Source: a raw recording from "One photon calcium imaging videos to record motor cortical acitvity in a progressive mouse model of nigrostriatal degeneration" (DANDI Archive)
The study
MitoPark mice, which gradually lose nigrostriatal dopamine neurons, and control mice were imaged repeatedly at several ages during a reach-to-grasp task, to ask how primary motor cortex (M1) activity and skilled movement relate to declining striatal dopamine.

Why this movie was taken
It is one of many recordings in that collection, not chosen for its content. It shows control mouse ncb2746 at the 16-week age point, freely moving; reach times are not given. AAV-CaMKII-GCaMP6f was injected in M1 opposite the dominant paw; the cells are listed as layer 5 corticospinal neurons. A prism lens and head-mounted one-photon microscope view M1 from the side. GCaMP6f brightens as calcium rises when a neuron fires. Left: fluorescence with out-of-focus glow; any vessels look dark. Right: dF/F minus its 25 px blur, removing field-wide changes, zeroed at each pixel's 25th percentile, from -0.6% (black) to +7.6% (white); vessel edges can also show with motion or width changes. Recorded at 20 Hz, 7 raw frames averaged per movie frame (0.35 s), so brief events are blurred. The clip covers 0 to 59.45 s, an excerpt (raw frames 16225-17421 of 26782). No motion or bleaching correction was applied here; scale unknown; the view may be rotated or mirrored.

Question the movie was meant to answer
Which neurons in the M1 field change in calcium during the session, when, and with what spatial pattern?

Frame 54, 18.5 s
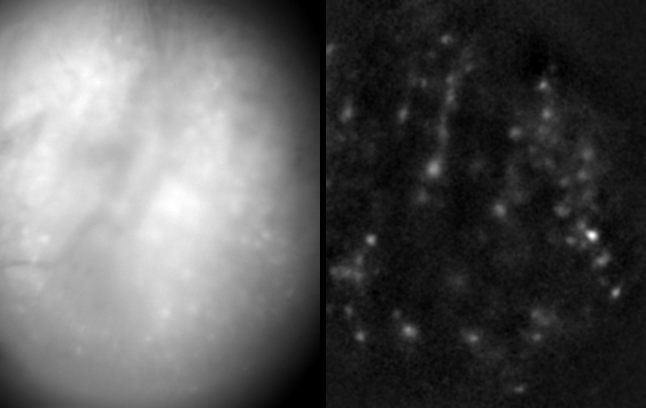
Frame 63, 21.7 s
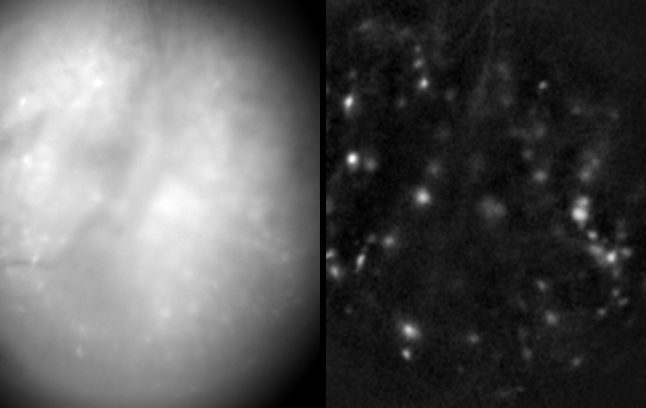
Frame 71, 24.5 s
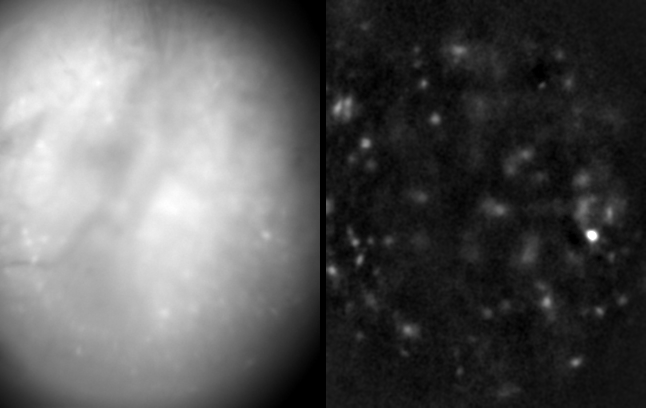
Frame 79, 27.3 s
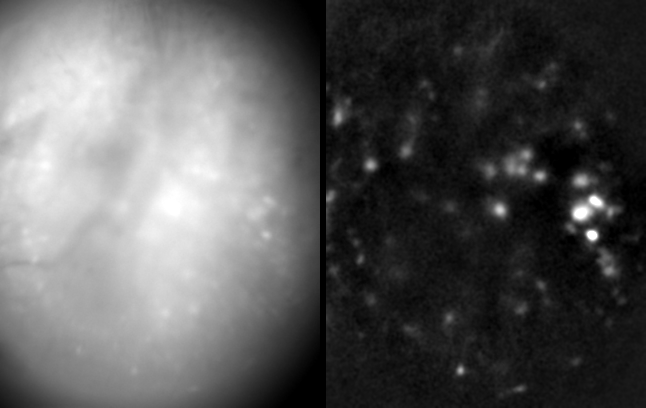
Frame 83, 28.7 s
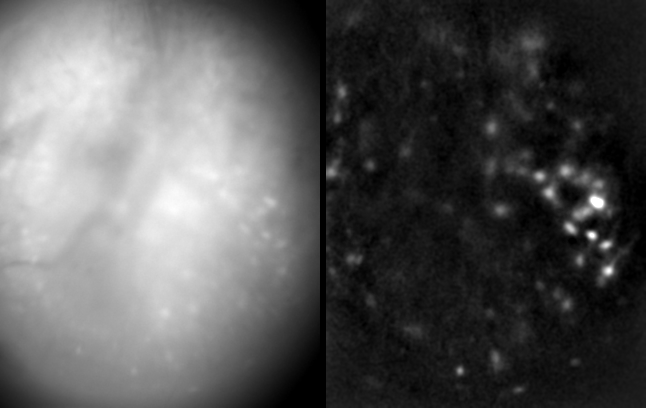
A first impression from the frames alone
Three field-wide glow and shift events fall about 21 s apart and each accompanies a local burst. The notes record raw glow peaks of about 2-3% near 16.1, 37.4 and 58.8 s, giving two nearly equal intervals, and say the glow tracks small sideways shifts of the image. A ring or chain burst lies within about a second of each (15.4, 37.4-37.8, 59.1 s). Inference: the glow may mark a repeated behaviour such as returning to the pellet or a posture change, so it could stand in for the missing reach times. Slow vascular or arousal rhythms and pure tissue motion are alternatives. Two intervals cannot establish periodicity, and bursts also occur without a recorded glow (4.9, 27, 45.8, 53.5 s).

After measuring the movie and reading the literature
Whole-field glow swells, unlinked to local bursts
Three times in a minute the whole motor-cortex image brightened by about 3% at 21-second spacing, but bursts of nearby cells were no more common then than at random moments, none of five other recordings showed even 21-second spacing, and the cause of the brightening, neural or optical, cannot be told from this movie.

The tests that would settle the behavioural reading, alignment to reaches or posture and the full recording, cannot be run here. What follows concerns what is seen; the cause is untested.

The first reader saw three moments when the whole M1 image brightened, about 21 s apart, each with a small shift and a local burst, and suggested a repeated behaviour.

The brightening is real. The field mean peaks at 16.10, 37.45 and 58.80 s, 3.0-3.4% above its lower quartile. All six regions rise, and the trace is unchanged when active cells are left out (r=0.998). But the three peaks top a continuously fluctuating trace. They come from the raw panel, so the dF/F processing did not create them; the excerpt does limit the count to two intervals.

The shift is real but small, 0.2-0.4 px. Glow follows image motion in part (r=0.55, about 30% of variance). In-plane motion is not enough: the peaks survive its removal and similar shifts elsewhere bring little glow.

The burst link is not supported. Activity does rise near all three peaks, but these windows are ordinary, and more than half of all frames lie within about a second of a burst. Random-time tests give p=0.13-0.66. A large burst at 30.4 s falls in the glow trough. The test would catch an added 0.4 points of active area but not 0.2. Against this reading, two other movies show positive glow-burst correlations: one vanishes with its slow trend; the other stays weak (r=0.27, p=0.04 uncorrected).

Regularity is weak. Surrogates match the even spacing 3-5% of the time, nominally favouring a rhythm but chosen after seeing it. None of five other movies shows even ~21 s spacing, though all five fluctuate field-wide.

The best-supported account is ordinary one-photon background. I cannot say whether it is mainly calcium or optics. Differences between event maps looked neural at first, but with active cells masked they are no larger than at other times, and static contrast scales with the glow, leaning towards an optical contribution. Dark pixels show no vessel-specific change, which does not exclude blood signals.

The CNMF-E paper describes such background and its causes; striatal neuropil glow has been read as network activity. The source study motion-corrected its videos and used CNMF-E, and I found no report of the glow in the passages read. What is left as new is only a negative check in these clips.

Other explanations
(1) Motion, focus or light coupling, about 35% as main cause. For: glow-motion link in 4 of 6 movies after high-pass; contrast scales with glow. Against: about 30% of variance here, peaks survive in-plane motion regression, and equal shifts elsewhere bring little glow. Axial shift is not measured directly.
(2) Movement- or arousal-linked neural activity, such as posture adjustment before a reach. Untested, no behaviour times. For: glow goes with image motion, and the source describes such adjustments. About 35% that some peaks accompany a body movement; this overlaps with the causes listed.
(3) Haemodynamics, about 15%. 739 locally dark pixels, not verified as vessels, rise like the rest (2.1/1.7/1.6 vs 2.3/2.1/1.5%), which does not exclude it.
(4) Lamp or sensor gain, about 10%. For: mostly uniform dF/F, map spread no larger than at other times, and a uniform 2.2% gain injected leaves spread unchanged, so the maps cannot reject it. Against: it would not explain the link to motion.
(5) True ~21 s rhythm, about 5%. Nominal p 0.03-0.05 after selection; 0 of 5 repeats.
(6) Glow and bursts coupled too weakly to detect with three events: not excluded.

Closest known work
PMC5871355 (passages opened; CNMF-E), nearest: microendoscopic data carry large background with much larger variance than single-cell signals and similar timescales, attributed to out-of-focus fluorescence, neuropil, vessel haemodynamics, bleaching and z-drift. Same: fluctuating field-wide glow. Differs: its example is dorsal striatum, with no burst-timing or interval test. Left as new: only a negative check of burst timing and spacing in these clips.
PMC6338468 (passages opened): striatal cholinergic interneurons in freely moving mice; bouts of widespread neuropil fluorescence precede somatic signals and are read as collective network activity. Same: diffuse glow can be neural. Differs: region, cell type, and a lead over cells not found here.
PMC13252005 (passages opened): the source study; does not report this in what I read.
PMC7647397 and PMC12119086 (search abstracts only): widefield fluorescence sources and haemodynamic contamination.

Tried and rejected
Burst enrichment by peak distance, circular shifts and random triplets: chance. Circular shifts wrap the clip end and peak detection misses the third burst there, so an edge-aware test was run. Lagged glow-burst correlations: none positive. Periodicity surrogates: marginal, post hoc. In-plane motion as sole cause: not enough. Event-map differences as evidence for calcium: withdrawn. Vessel-specific change: not seen in unverified dark pixels.
Processing: the glow is in the left panel at one fixed contrast, so dF/F, blur subtraction and baseline choice cannot create it. Seven-frame averaging limits timing to 0.35 s and could blur brief jerks. The excerpt limits the count to two intervals and ends 0.65 s after the third peak, so later, higher values are unknown. The right panel removes field-wide change; its plain mean correlates -0.68 with glow, probably from display processing (inferred), so bursts were recomputed from motion-corrected left-panel data. Two scripts failed and were rerun (12, 27).

